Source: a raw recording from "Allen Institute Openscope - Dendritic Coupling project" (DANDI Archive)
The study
The authors image visual cortex of awake, head-fixed mice, free to run on a wheel, at two depths at once. They ask whether coupling between distal apical dendrites and cell bodies of pyramidal neurons depends on how well visual input matches predictions. Mice are habituated to Gabor-patch sequences and natural movies, whose patterns are violated in later sessions.

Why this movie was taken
It is one of many recordings in the collection, a session with regular sequences and no violations. Male mouse 690226 (Cux2-CreERT2;Camk2a-tTA;Ai93, 149 days old), anteromedial visual area. Layer 2/3 pyramidal neurons express GCaMP6f (brighter when calcium rises). Left: nominal depth 49 µm, aimed at apical dendrites, may include upper somata. Right: 167 µm, aimed at cell bodies. Bright cells can ghost at the same spot in the other panel. Blank screen 0 to 9.9 s; then Gabor sequences to 50.1 s (four 0.3 s images, 0.3 s blank, repeating every 1.5 s). Recorded running speed is 0 throughout. Excerpt of 160 frames, about 0.32 s apart, each averaging 3 raw frames, so single images are barely resolved. Motion-corrected and denoised by the authors; fixed contrast, set separately per panel. No scale; orientation may be rotated or mirrored.

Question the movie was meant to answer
Does activity at each depth change between blank screen and regular Gabor sequences, and is it related across the two planes?

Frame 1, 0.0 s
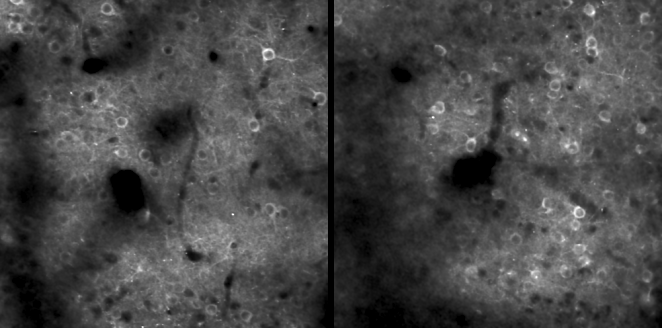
Layer 2/3 pyramidal neurons of the anteromedial visual area are being sampled at two depths in a still mouse facing a blank screen. Cytosolic GCaMP6f is largely excluded from their nuclei, so the cell bodies appear as rings, while the finer mesh between them is neuropil, mostly their dendrites and axons. The shallow plane is dominated by this mesh but also contains ring-shaped somata, one of them bright with a process leaving it, so it is not a purely dendritic sample. The deeper plane cuts more somata, including one beside the large vessel with dendrites still attached. Blood vessels carry no indicator and absorb light, leaving dark trunks and branches; small dark discs are probably unlabelled cells or capillaries in cross-section.

In such neurons, basal and perisomatic inputs drive spiking, whereas distal apical dendrites gather feedback and other long-range input. Spikes and dendritic events both admit calcium, which GCaMP6f reports over hundreds of milliseconds. The experiment asks whether a regular Gabor sequence changes activity at each depth, and whether the two depths change together.

For now this is the reference state: a minority of cells are bright, but one frame cannot separate recent firing from high indicator expression or resting calcium.

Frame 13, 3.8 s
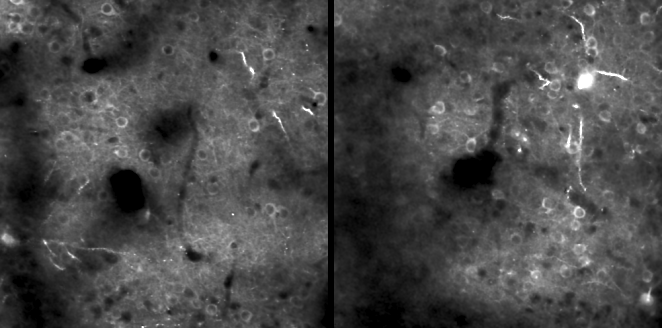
With the screen still blank, a few pyramidal neurons fire strong spontaneous calcium transients while most of the network stays unchanged. At 2.5 s a neuron in the lower corner of the deep plane brightens, with faint dendrite segments nearby, and is fading by 3.8 s. Then a second deep soma, barely visible until 3.5 s, saturates along with dendrites radiating around it, some of which were already lit at 3.5 s while the soma was still rising.

Calcium reaching soma and branches together suggests a spike burst invading the dendrites, possibly with local dendritic spikes; thin branches show calcium sooner, so their early rise does not show where it began. Shallow dendrite segments above this cell brighten over the same frames. They do not overlie the deep branches, so they are not simple ghosts and are probably its apical tuft, although the connection is unseen. A separate shallow neuron at the edge, beside the dark vascular band, brightens more modestly with several branches, perhaps its own.

The shallow soma that was bright at the start has dimmed by 1.3 s, so that signal was largely recent activity rather than high expression. As it dims, a beaded process near it lights at 1.3 to 1.6 s, probably an axon with boutons; this timing does not favour it being that soma's own.

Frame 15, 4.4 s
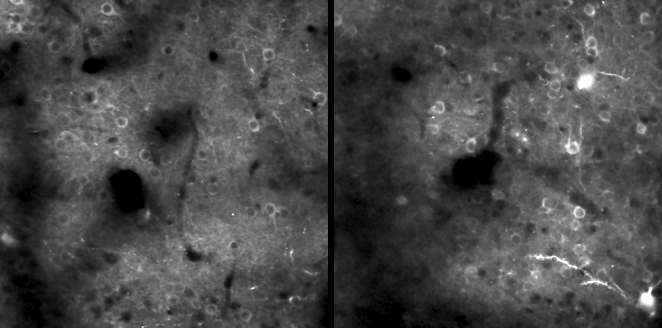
Spontaneous firing passes from one neuron to another rather than spreading through the network. The deep corner neuron, which was fading after its 2.5 s transient, fires again by 4.4 s. Its soma saturates and its dendrites, only slightly brighter at 4.1 s, flare far along their length, with a knobbly outline that probably reflects spines. Such extensive calcium entry suggests a spike burst invading the branches, though local dendritic spikes could contribute. Small shallow segments near this cell brighten too; some may be its tuft, but those overlying bright deep branches could be ghosts.

The earlier deep neuron is recovering: its branches fade over about 0.6 s while its soma stays bright. Thin dendrites, with more membrane per volume, probably clear calcium faster, although saturation may hide somatic decline. The shallow segments above it fade alongside, strengthening their assignment to its tuft. The shallow edge cell and nearby branches also dim together. A deep soma beside the fading dendrites brightens more modestly.

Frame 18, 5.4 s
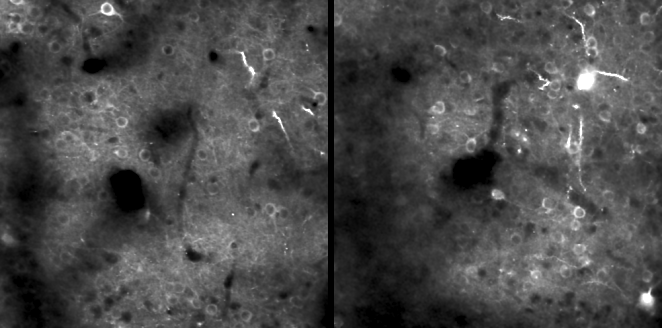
The second deep neuron fires again, about 1.3 s after its previous transient and still under a blank screen. Its branches are dim at 4.7 s, then light together by 5.0 s and stay bright at 5.4 s, while its soma blooms further, suggesting continued or repeated spiking. The shallow segments brighten in the same step, strengthening their assignment to its apical tuft. This points to cell-wide calcium entry, probably spikes invading the dendrites with possible local dendritic spikes; the sampling cannot show which compartment led. A segment beside another shallow edge cell joins both events although that cell stays unchanged, so it probably belongs to the same tuft. The neuron beside the vascular band and its branches, lit at 3.8 s, do not rejoin, so its event at 3.8 s was separate.

The deep corner neuron's branches fade by 5.0 s while its soma stays bright, repeating the faster dendritic recovery. A different shallow soma, near the field's margin, brightens from 4.7 s, just before the deep burst, while the one active at the start stays near rest. A deep soma near the large vessel follows at 5.4 s. Most neurons remain unchanged.

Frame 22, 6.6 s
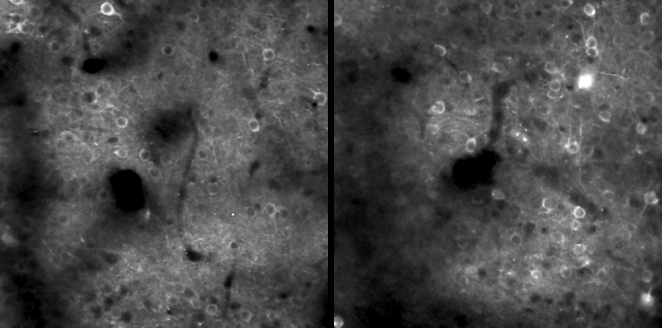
The second deep neuron is clearing calcium after its burst, with no sign of another under the blank screen. Its deep dendrites and the shallow segments above it dim together from 5.7 s. By 6.6 s the shallow segments are almost lost in the neuropil, but the deep branch nearest the soma is still traceable. The soma stays saturated and only begins to shrink in apparent size, so its peak and early decay are hidden. This repeats the slower somatic recovery, which fits its smaller surface-to-volume ratio, although later somatic spikes cannot be excluded.

The segment beside the shallow edge cell follows the same decay, so it more likely belongs to this neuron's tuft than to that cell.

Elsewhere activity turns over cell by cell. The deep soma near the large vessel fades by 6.0 s, and the active shallow soma dims by 6.6 s. A deep cell in the opposite lower corner appears from 6.3 s, and another near the edge, with a process, brightens at 6.6 s.

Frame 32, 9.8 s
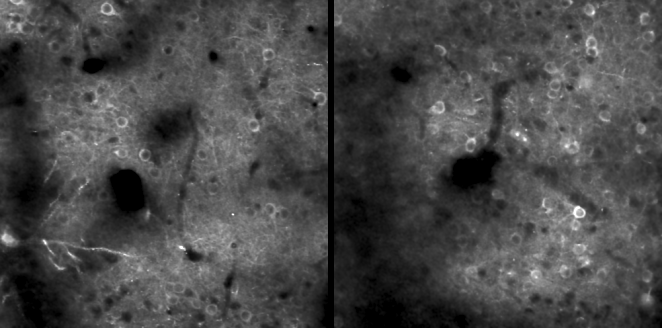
Spontaneous firing returns to the shallow neuron whose soma lies beside the dark vascular band. At 9.8 s it brightens while the same branches that lit with it at 3.8 s light together again, more strongly, which favours their being its own dendrites. The band probably shadows their link to the soma. Such widespread calcium entry fits spikes invading the dendrites, with possible local dendritic spikes. The rise starts at 9.5 s, before the blank period ends, so it is not a visual response, and no deep counterpart appears.

Earlier, a deep ring-shaped soma saturates at 8.8 s, with the dendrites around it brightening, then returns to a bright ring by 9.8 s. The shallow beaded process near the edge flares over the same period, again while the neighbouring shallow soma is quiet, so it probably belongs to another cell; one shared event is too little to assign it to the deep neuron. A shallow corner cell flares with a process at 6.9 s and decays over the next second.

The two earlier deep bursters fade without visibly firing again. The second is nearly lost by 9.8 s, consistent with slow somatic calcium clearance.

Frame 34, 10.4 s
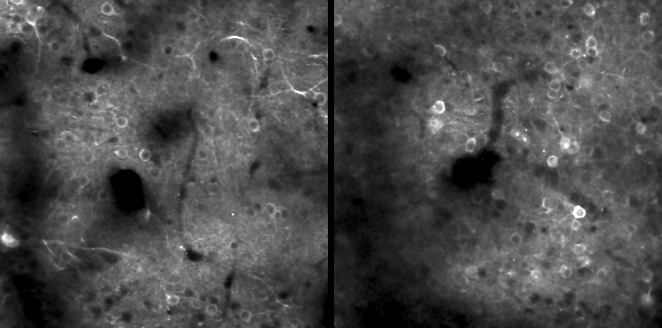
Several neurons at both depths raise calcium within about half a second of the first Gabor sequence, making this the first candidate visual response. Shallow branches begin to brighten at 10.1 s and are bright by 10.4 s in an arc and a fork on either side of the quiet shallow pyramidal soma that was bright at the start. These segments rise in step and may be one neuron's tuft, so there are fewer separate responders than bright sites. A shallow corner soma with a descending process joins by 10.4 s, as does a branch elsewhere. In the deep plane, one soma starts to rise at 10.1 s; by 10.4 s it is brighter, and others join, including a neighbouring soma with a process, a pair left of the vessel, and the ring-shaped soma that saturated at 8.8 s.

Near-synchronous entry could reflect visually driven spikes invading tufts, local dendritic events, or both. No branch can be traced to a deep soma, and one onset cannot exclude spontaneous activity.

The shallow neuron beside the vascular band is separate, since it began before the Gabors: its dendrites stay bright at 10.1 s, then fade by 10.4 s while its soma remains bright. Another shallow soma peaks at 10.1 s and is already dimming. Most somata remain unchanged, so any response is sparse.

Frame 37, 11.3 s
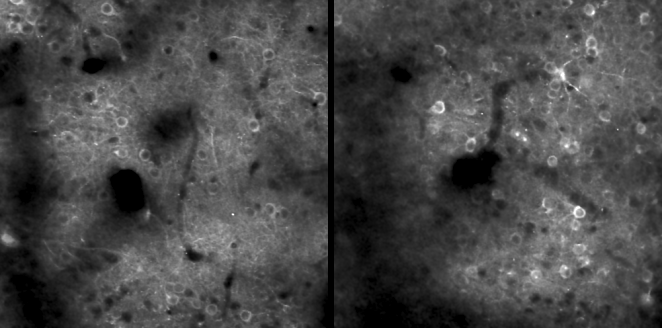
The neurons that joined the first Gabor onset now recover, while a different deep neuron fires late in the same cycle. Shallow dendrites remain bright at 10.7 s, then fade at several separate sites by 11.0 s and mostly sink into the neuropil by 11.3 s. In the deep plane, one soma left of the vessel peaks near 10.7 s and its partner dims, as do the soma with a process and its neighbour. The brightest somata remain visible as rings, again consistent with slower somatic clearance.

Between 11.0 and 11.3 s, a previously faint deep neuron wedged among ring-shaped somata lights up together with several radiating dendrites, probably as spikes invade them. This falls around the last image and the following blank, so it could be a late or offset response, or spontaneous. No clear shallow partner brightens with it, though its tuft may lie outside the shallow plane. One short shallow segment by a vessel brightens earlier, at 11.0 s.

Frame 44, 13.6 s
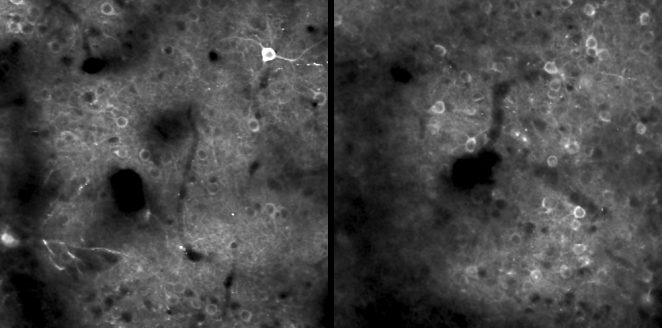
Large, cell-specific transients continue during the Gabor sequences, but the many-cell rise seen at the first onset does not repeat. Few cells respond as the second cycle begins near 11.4 s, so that rise looks less like a reliable onset response, though adaptation or chance could explain this.

A shallow pyramidal neuron creeps up from about 12.3 s, but its calcium rises steeply only between 12.9 and 13.2 s, as the third cycle opens, and it saturates with its dendrites lit. The build-up over several frames suggests repeated spiking, and the steep phase could be stimulus-driven. The beaded process beyond it flares again by 13.6 s. No deep soma fires strongly with it; a thin deep dendrite segment reappears from 12.9 s, of uncertain origin.

The neuron beside the vascular band fires again at 13.6 s, and the same branches flare, though less strongly than at 9.8 to 10.1 s, supporting their assignment to it. Its earlier event began on the blank screen and this one falls about 0.7 s into a cycle, so it shows no common stimulus phase.

The late-firing deep neuron peaks near 11.7 s; its dendrites fade by 12.0 s and its soma by 12.6 s.

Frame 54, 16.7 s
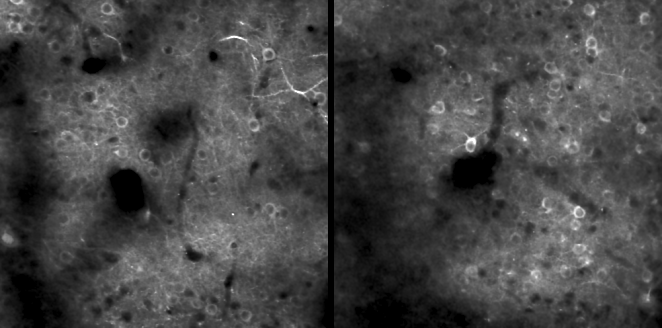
Dendritic and somatic calcium now separate in the shallow plane. The shallow pyramidal neuron recovers to a bright ring by 14.2 s, fires again at 14.8 s with its dendrites, then returns almost to rest by 16.7 s. Yet from 16.4 s the arc and fork around it flare, the same branches that lit at the first Gabor onset. Because its soma keeps dimming and was quiet then too, they are probably the tuft of another neuron whose soma is unidentified; local dendritic spikes in its own branches are less likely but not excluded. The beaded process fades through the 14.8 s burst, so it probably belongs to another cell too.

A deep soma near the vessel branch is bright from 13.9 s, saturates at 14.2 s and fades by 15.1 s without a clear shallow partner. The deep soma beside the large vessel, with dendrites, lights at 16.7 s, just after the tuft; one coincidence cannot link them.

The neuron beside the vascular band shows somatic brightening at 14.5 s while its branches fade, perhaps from further spikes. The pyramidal burst and the tuft flare each begin 0.4 to 0.5 s into a cycle, but the other events do not share that phase.

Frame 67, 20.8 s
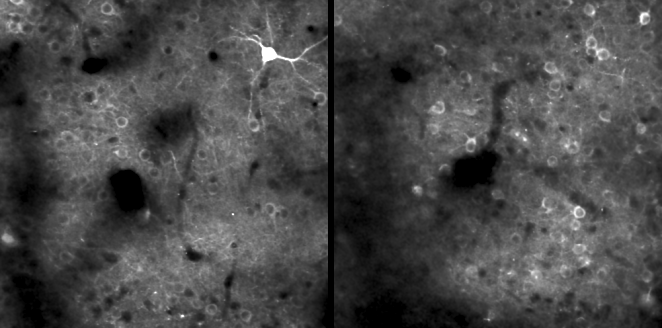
The shallow branches that flared at 16.7 s now look more clearly like another neuron's tuft. They fade by 17.3 s and partly relight from 18.3 s, peaking near 19.2 s, while the nearby shallow pyramidal soma stays a quiet ring. When that soma saturates at 20.8 s, calcium fills a different, visibly attached set of dendrites, and the strongest earlier fork stays dim. The neuron goes from ring to full arbor between 20.2 and 20.8 s, probably a spike burst invading its dendrites.

The deep corner neuron that burst on the blank screen fires again from 17.0 s, peaking at 17.3 s with its long dendrites. The same small shallow segments that lit with its 2.5 and 4.4 s events light with it again. Most have no bright deep structure beneath them, so this repeated pairing makes them very probably its tuft. Both sets are gone by 18.0 s while the soma decays over seconds.

At 20.8 s, about 0.4 s into a Gabor cycle, several deep somata and a short shallow dendrite also brighten. This is a second candidate onset response, but intervening cycles gave no such shared rise, so coincidence remains possible.

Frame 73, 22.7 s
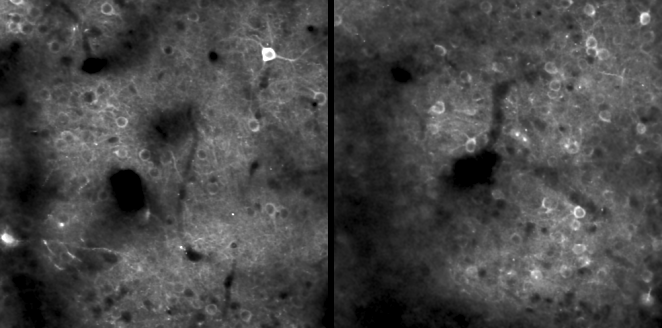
Two deep neurons peak near each other in the same Gabor cycle, but they do not start together. A corner soma has been raised since 20.8 s and saturates by 21.4 s with a long dendrite lit. A lower-field soma starts to rise only at 21.1 s, saturates at 21.4 s, about 1 s into the cycle, and dims by 21.7 s. The corner cell's dendrite fades by 22.1 s and its soma more slowly. Neither recruits clear shallow branches beyond tiny spots near the corner, which could be ghosts.

The shallow pyramidal neuron stays saturated to 21.7 s, then becomes a bright ring, its dendrites draining first.

About 0.5 s into the next cycle, at 22.4 s, the neuron beside the vascular band fires again: its soma rises in the same frame as the branches that lit with it at 3.8, 9.8 and 13.6 s, and both brighten further by 22.7 s. Four joint events make these branches almost certainly its own dendrites, probably invaded by spikes. No deep soma fires with it, and the previous cycle's several-cell rise does not repeat, so a reliable onset response looks still less likely.

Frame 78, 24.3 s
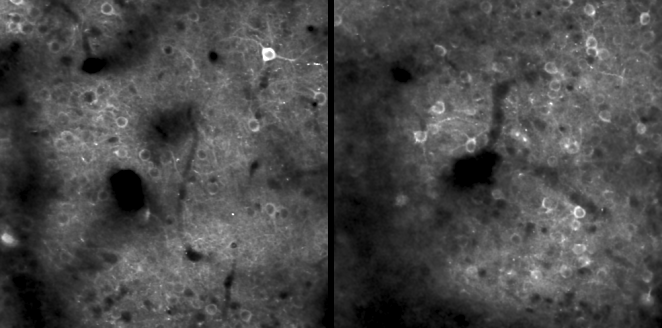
The neuron beside the vascular band is recovering, and firing passes to a deep neuron left of the large vessel. The shallow branches fade sharply by 23.0 s and nearly vanish by 23.3 s, while their soma decays slowly, the same order of recovery as in its earlier events. A small spot beside a shallow ring-shaped cell peaks separately at 23.0 s, then fades.

The deep neuron is indistinct at 24.0 s, but at 24.3 s its soma brightens with a thin process and nearby branches, probably as spikes invade its dendrites. A fainter deep soma appears with it. Tiny shallow spots nearby could be tuft or ghosts.

The beaded process relights at 23.6 s and stays bright. The neighbouring shallow pyramidal soma has been bright since its 20.8 s burst, during which the beads stayed dim, and now rises only slightly. The beads are therefore probably another cell's axon, although the two structures align closely and a local event remains possible.

The beads begin just after the cycle that starts at 23.4 s and the deep neuron fires 0.9 s into it, so again no shared onset response appears.

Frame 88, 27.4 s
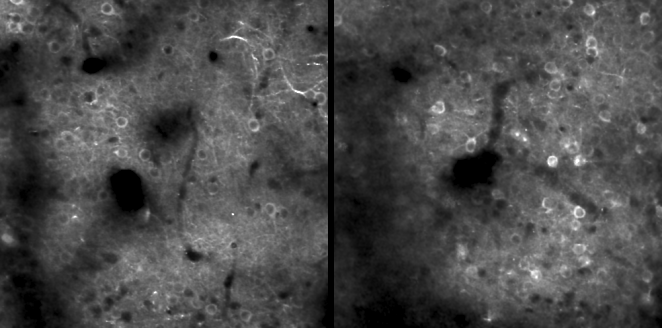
Calcium again rises in shallow branches while the nearby shallow pyramidal soma is quiet. That soma stays bright with fine dendrites lit to 25.8 s, long after its 20.8 s burst, which suggests further spiking, then falls to a dim ring by 26.8 s. As it quiets, the earlier fork faintly reappears, strengthens by 26.8 s and flares at several segments by 27.4 s, further supporting another neuron's tuft. The beads flare again from 26.8 s too, with the soma quiet, so they probably do not follow this soma either.

In the deep plane, the neuron left of the large vessel fades by 24.9 s, and a small soma right of the vessel saturates only at 25.8 s. The lower-field soma that fired at 21.4 s flares again at 27.1 s. At 27.4 s two somata farther right saturate, one previously a faint ring, with weaker rises lower down and small shallow spots. They are seen after the tuft began brightening; neither can be called its source. This cluster falls 1 s into the cycle, unlike the earlier candidate onset responses.

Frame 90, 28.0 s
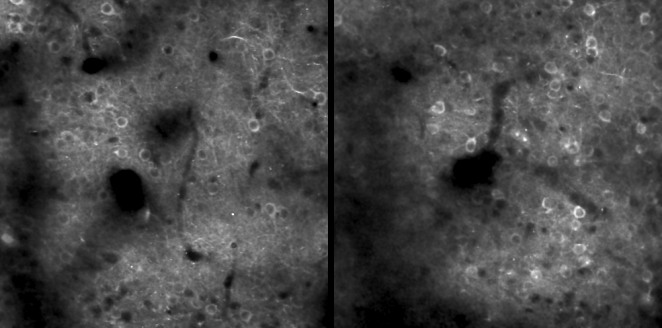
The network quiets as the Gabor images give way to the blank, and the burst at the end of the last cycle drains. The two deep somata that saturated at 27.4 s are already much dimmer by 27.7 s, and by 28.0 s one is a weak ring and the other barely stands out. This is faster than the multi-second decays after the large bursts, so these were probably brief events of few spikes. The weaker deep rises lower down and the small shallow spots subside too, while a ring-shaped soma below the pair stays steadily bright, which fits high expression or resting calcium rather than new firing.

The shallow tuft drains more slowly: at 28.0 s it still holds about half of its rise, while most of the beads have faded. It began before the two somata appeared active and outlasts them, making either less likely as its source.

The next cycle began only about 0.1 s ago, too recently to judge a response.

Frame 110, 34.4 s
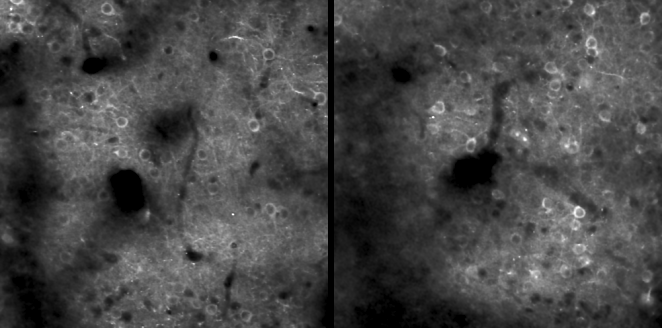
The nearby shallow pyramidal neuron and the unidentified tuft around it separate again, this time with the soma active first. The soma starts at 31.2 s, about 0.3 s into a cycle, peaks near 31.8 s with an attached process lit, stays raised at 33.4 s and is a dim ring by 34.4 s, a slow decline that suggests repeated spiking. The fork stays dim through that peak, then relights from 34.0 s as the soma quiets, strengthening its assignment to another neuron, still without a matching deep soma. The beads brighten near the somatic peak while the fork is dim, so this event alone would fit their being this neuron's axon.

A shallow corner cell flares with a process at 30.3 s. In the deep plane, the corner soma that fired at 21.4 s climbs in steps from 30.3 s to a peak at 32.1 s and recovers by 34.4 s, probably after sustained firing. The ring-shaped soma that saturated at 8.8 s fires again abruptly at 32.5 s and decays over about 2 s. The deep neuron in the opposite corner, which burst on the blank screen, flares more weakly with its branch at 33.7 s. These deep times span the Gabor cycle and show no shared locking.

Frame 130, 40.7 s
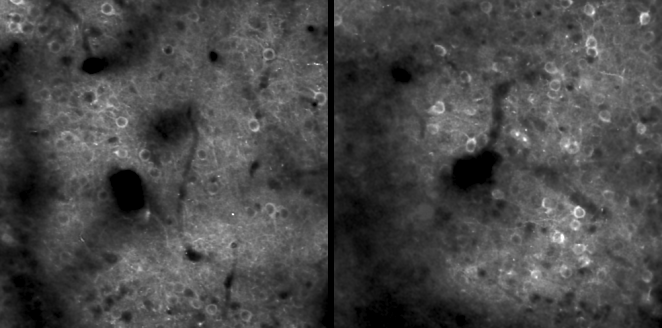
The shallow pyramidal neuron fires again, and the beaded process near it now behaves independently. The fork fades by 35.3 s; at 35.6 s, about 0.2 s into a cycle, the soma saturates with attached dendrites, probably as a spike burst invades them. The fork does not relight with this burst, again consistent with another neuron's tuft. The soma declines until 38.4 s, rises a second, smaller time from 38.8 s, early in another cycle, and is a dim ring by 40.7 s. The beads stay dim through the 35.6 s burst but flare from 39.4 s as the soma quiets, remaining partly lit at 40.7 s. They therefore probably form another cell's axon, though a local event remains possible.

The deep corner soma also saturates at 35.6 s, in the same frame as the shallow neuron, decays over several seconds, and flares less strongly at 39.4 to 39.7 s. It lies at a different lateral position, so this is not a ghost; shared drive or chance could explain it. It fired strongly while the beads were dim, so it is an unlikely source for them. A deep pair beside the vessel brightens at 38.4 s, and lower deep somata rise by 40.7 s. Across cells these events fall at different Gabor phases.

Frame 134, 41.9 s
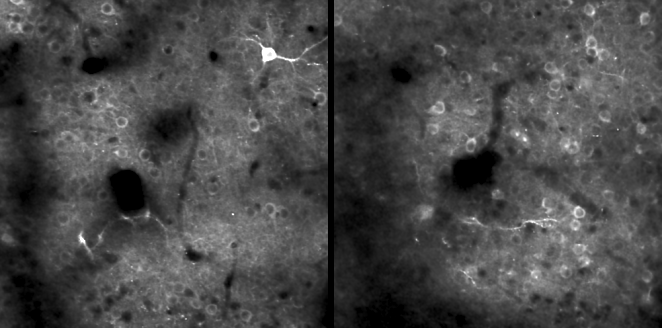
Calcium enters neurites at both depths almost together, about 0.2 to 0.5 s into the Gabor cycle. In the shallow plane, branches below the large vessel and a separate fork nearby are faint at 41.6 s and flare by 41.9 s. Over the same two frames a long deep dendrite lights without an identified soma, and a hazy deep soma and a thin process brighten by 41.9 s. These could be parts of one neuron, but no link is visible. At least one tiny deep spot lies directly beneath the bright shallow fork and may be its ghost.

The shallow pyramidal neuron is still at rest at 41.3 s, jumps by 41.6 s, just after the cycle begins, and saturates with attached dendrites by 41.9 s, probably from repeated spikes. Its 35.6 and 38.8 s rises also began early in a cycle, so it may respond to the first images of some sequences. The beads barely change, further weakening their assignment to it.

A lower deep soma peaks separately at 41.0 s and fades. This is another candidate onset response, but the intervening cycles lacked one, which leaves coincidence possible for the other cells.

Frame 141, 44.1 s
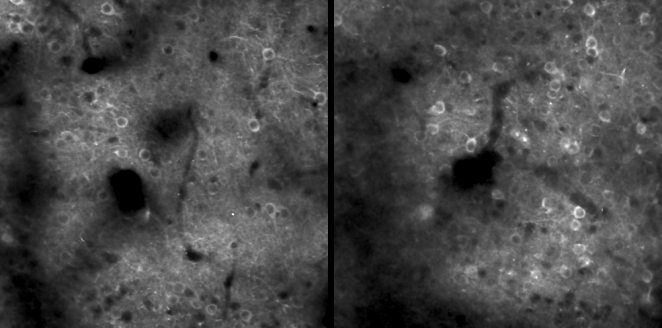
The calcium event that crossed both planes peaks and drains, now looking more like one deep neuron's burst. The long deep dendrite, the process above the hazy soma and a separate lower segment peak together near 42.2 s, while the soma keeps rising to 42.5-42.9 s and then fades slowly. These neurites are spread around that soma, so they are probably its dendrites invaded by spikes, although no link is visible. The shallow fork and the branches below the large vessel lie close to it in lateral position and follow much the same course, dimming from 42.9 s and almost gone by 43.5 s, so they are probably its tuft. The later somatic peak does not prove dendritic initiation, because a larger compartment accumulates and clears calcium more slowly.

The shallow pyramidal neuron's dendrites drain by 42.9 s and its soma returns to a ring by 44.1 s. A curved branch nearby brightens modestly at 43.8 s as that soma quiets, perhaps the unidentified tuft again.

The cycle beginning at 42.9 s evokes no comparable shared rise, weakening an onset-response interpretation.

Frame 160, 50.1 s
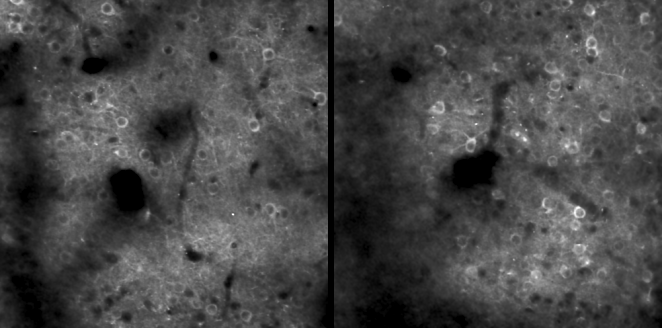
Firing stays sparse and cell-specific as the last Gabor cycles play. At 45.1 s, about 0.7 s into a cycle, the deep neuron left of the vessel that fired at 24.3 s saturates with its processes and is much dimmer by 46.0 s, probably after a brief spike burst. A shallow corner soma with a descending process lights with it, as it did at the first Gabor onset, while the neuron beside the vascular band stays silent. The arc beside the quiet shallow pyramidal soma and the fork near the edge cell light together too, rising from 44.8 s, outlasting the deep burst and fading by 47.3 s, so both belong with the unidentified tuft; the deep soma, far away laterally, is an unlikely source.

Separate shallow segments flare lower down at 46.0 s. The shallow pyramidal neuron rises from 47.9 s, 0.5 s into a cycle, and saturates with attached dendrites at 48.2 s, then becomes a bright ring by 49.2 s and a dim one by 50.1 s.

Overall, strong transients occurred on the blank screen too and most cells never locked to the Gabors. The shallow pyramidal neuron is the exception: its rises after Gabor onset all began within about 0.6 s of a cycle start, though it skipped most cycles. A few deep neurons probably share events with shallow tufts; general coupling would need more cells.

